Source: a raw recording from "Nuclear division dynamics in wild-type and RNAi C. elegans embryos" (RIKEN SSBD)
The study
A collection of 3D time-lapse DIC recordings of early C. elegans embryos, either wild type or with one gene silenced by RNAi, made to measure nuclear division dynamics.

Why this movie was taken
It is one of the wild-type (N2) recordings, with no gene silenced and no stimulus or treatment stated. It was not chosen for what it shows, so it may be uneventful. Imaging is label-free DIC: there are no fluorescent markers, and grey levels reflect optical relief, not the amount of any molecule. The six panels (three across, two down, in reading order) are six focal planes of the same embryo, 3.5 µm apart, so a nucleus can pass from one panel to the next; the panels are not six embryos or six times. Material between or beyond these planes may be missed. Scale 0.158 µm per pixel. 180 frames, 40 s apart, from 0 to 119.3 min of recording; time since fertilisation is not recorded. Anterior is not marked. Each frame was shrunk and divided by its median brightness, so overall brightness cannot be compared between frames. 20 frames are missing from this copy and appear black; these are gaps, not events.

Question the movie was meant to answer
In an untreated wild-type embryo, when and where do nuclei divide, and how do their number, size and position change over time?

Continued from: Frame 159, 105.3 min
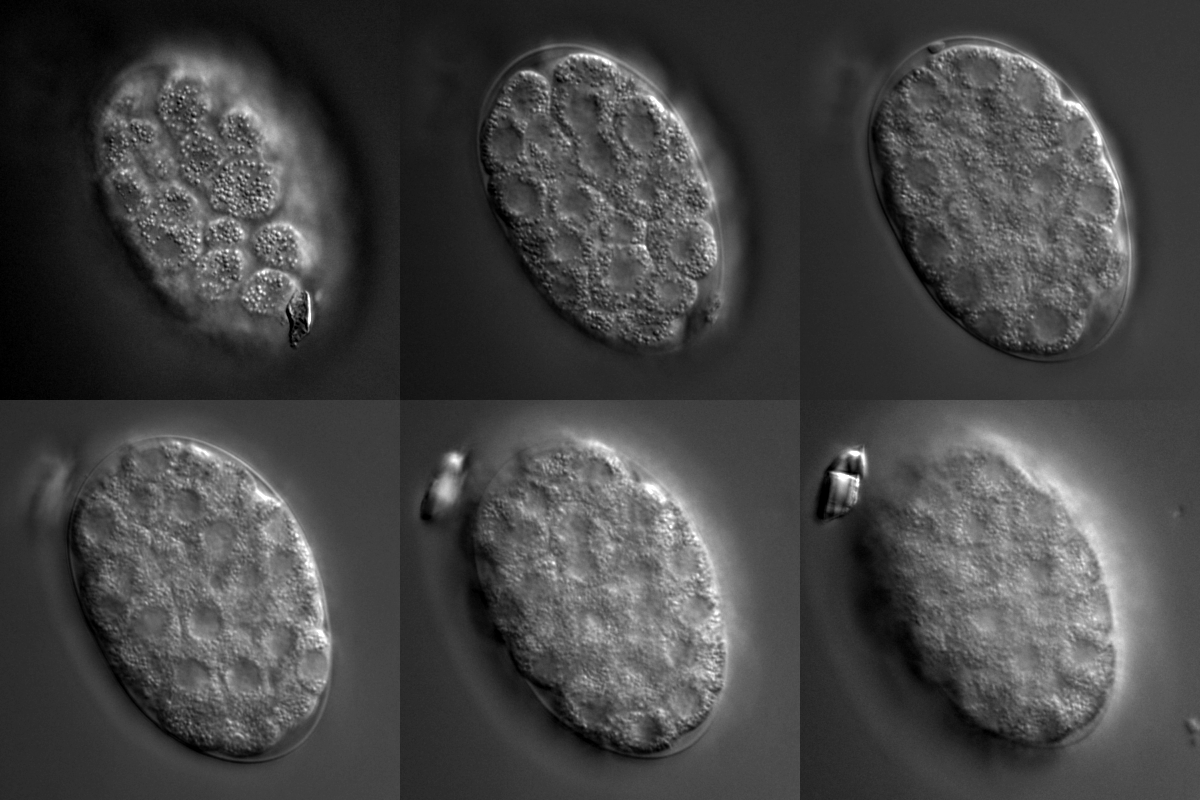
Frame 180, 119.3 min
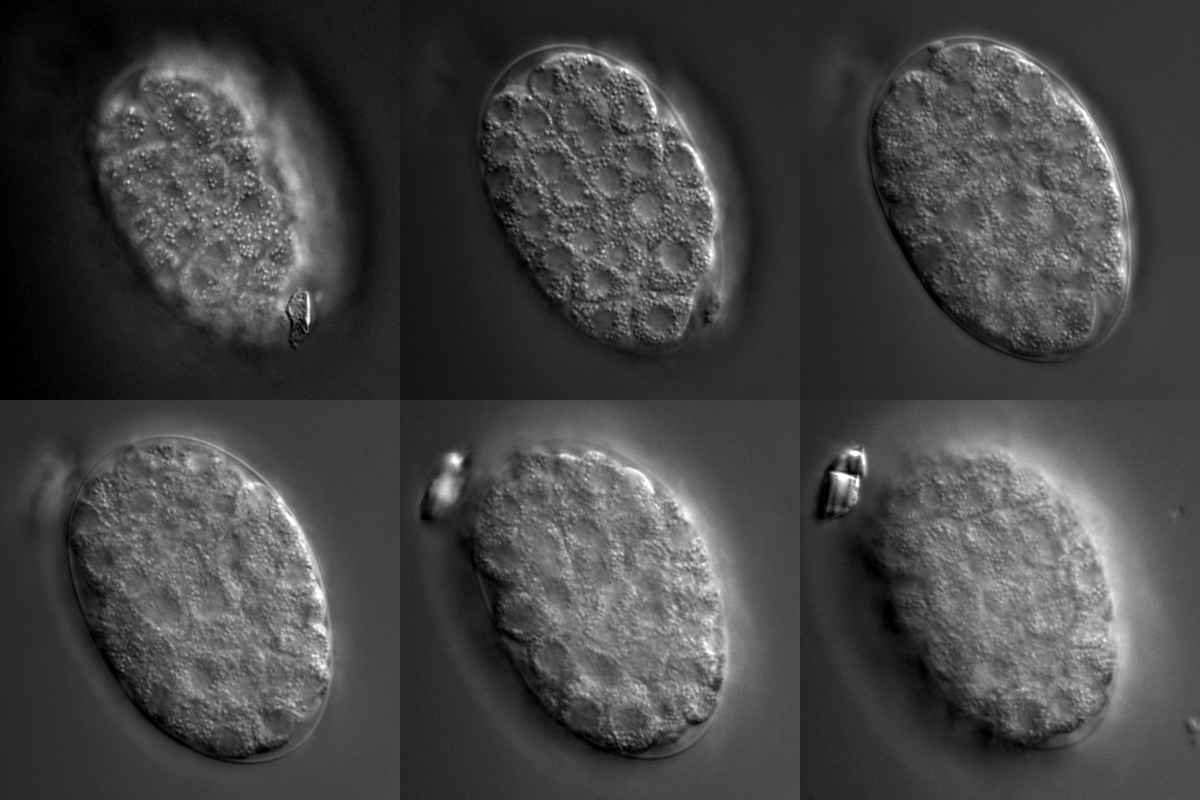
AB's sixth visible division round has run through the outer layer, and most daughters are now back in interphase. Many AB nuclei were lost only between about 106 and 109 min, and some rounded surface cells were still cleaving at about 111–112 min. Crisp small nuclei, mostly 3–4 µm across, then spread through the second plane, and by 119.3 min the surface clefts have mostly flattened, probably as cortical tension fell and adhesion returned. This round came about 25 min after the last. If every AB cell took part, the embryo has roughly 85–90 cells, although six planes cannot confirm that count.

Larger nuclei near the posterior tip probably belong to C descendants that divided earlier and have regrown nuclei. A straight boundary ran across the embryo just anterior to them from about 108.7 to 115 min, perhaps reflecting junctional tension between aligned cells.

Deeper cells remain on their own clocks. The four nuclei grouped in the fourth plane, probably E's granddaughters, persist to the end, with at most one losing definition, so the endoderm stays in a long interphase beneath the dividing ectoderm. Large clear areas in the fifth plane at 117.3 min have become elongated, with boundaries between them. These cells, probably MS descendants, may be dividing as the recording ends.

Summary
An untreated *C. elegans* zygote partitions a fixed volume into ever smaller cells, each lineage keeping its own cycle. Microtubule spindles presumably separate the chromosomes, while actomyosin rings cut the cells.

The zygote cleaved unequally into AB and P1 by about 5 min. AB divided at 16–17 min and P1 at about 18 min, giving a rhombic four-cell embryo by 18.7 min. AB's daughters divided at about 29 min with a left-right skew, EMS at about 32 min and P2 at 35–36 min, making eight cells by 36.7 min. Further AB rounds cleaved near 43, 59, 82 and 107 min. MS and E divided at about 47–51 min, C at 52–54 min and P3, unequally, at about 59 min. The MS daughters followed at 66–68 min, the C daughters at 75–77 min and, after a far longer cycle, the E daughters at about 86–90 min.

Interphase nuclei swelled, lost their outlines at mitosis and re-formed smaller in the daughters. Mature AB nuclei shrank from about 8 µm at the four-cell stage to mostly 3–4 µm at the end. By 119.3 min, small nuclei packed the outer layer, with an estimated 85–90 cells if all AB cells divided. Gastrulation probably began around 60–74 min: the E daughters left the surface, and four probable E granddaughters later lay inside, though apical constriction was not resolved.

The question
The movie answers partly: clearly to about eight cells, well enough to follow most founder lineages to about 26, then progressively less well. Nuclei number two after first cleavage (about 5 min), four near 19 min and eight by 36.7 min. AB descendants divide nearly together, ahead of EMS and then P2; MS, E, C and then P3 follow later. Nuclei often re-form near the new boundary, move toward the cell centre and enlarge before mitosis. The frames at 18.7 and 36.7 min show unequal daughters and their positions, while 58.7 min catches AB cells and P3 dividing beside interphase nuclei, probably Ca and Cp. By 119.3 min, nuclei are plainly smaller and more numerous. Six planes cannot give a full count, and the D division near 96 min, any P4 division and later MS divisions remain uncertain.

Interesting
1. AB cycles lengthened in a step: rounds came about 13, 14 and 15–16 min apart, then about 24 and 25. Shrinking cell volume, or a cell-cycle regulator becoming limiting near the 16-AB stage, could explain this; other work links AB cycle length to volume [PMC4309120]. I am fairly confident of the trend, less so of the exact intervals. Comparing embryos of different size, with PCNA reporters and altered CDC-25 dosage, would test it.

2. E's daughters took nearly 40 min to enter mitosis, while MS's daughters, born almost together with them, took about 18 min, and the E daughters left the surface during that wait. High WEE-1.1 is known to extend the E cycle [PMC4152275]. The timing is clear; the lineage names rest on position. Following ingression in *wee-1.1* mutants alongside a membrane marker would show whether the pause helps these cells move in.

3. ABpl's nucleus swung about 65° around the long axis between 34.7 and 39.3 min, mostly in the first 2 min, while the other tracked nuclei turned by about 30° or less, mainly afterward. ABpl probably moves actively, with a smaller turn of the whole cell mass inside the shell following it. The difference is clear, the angles are rough and the cause is a guess. Track all nuclei and cortical myosin in 3D, in compressed and uncompressed embryos.

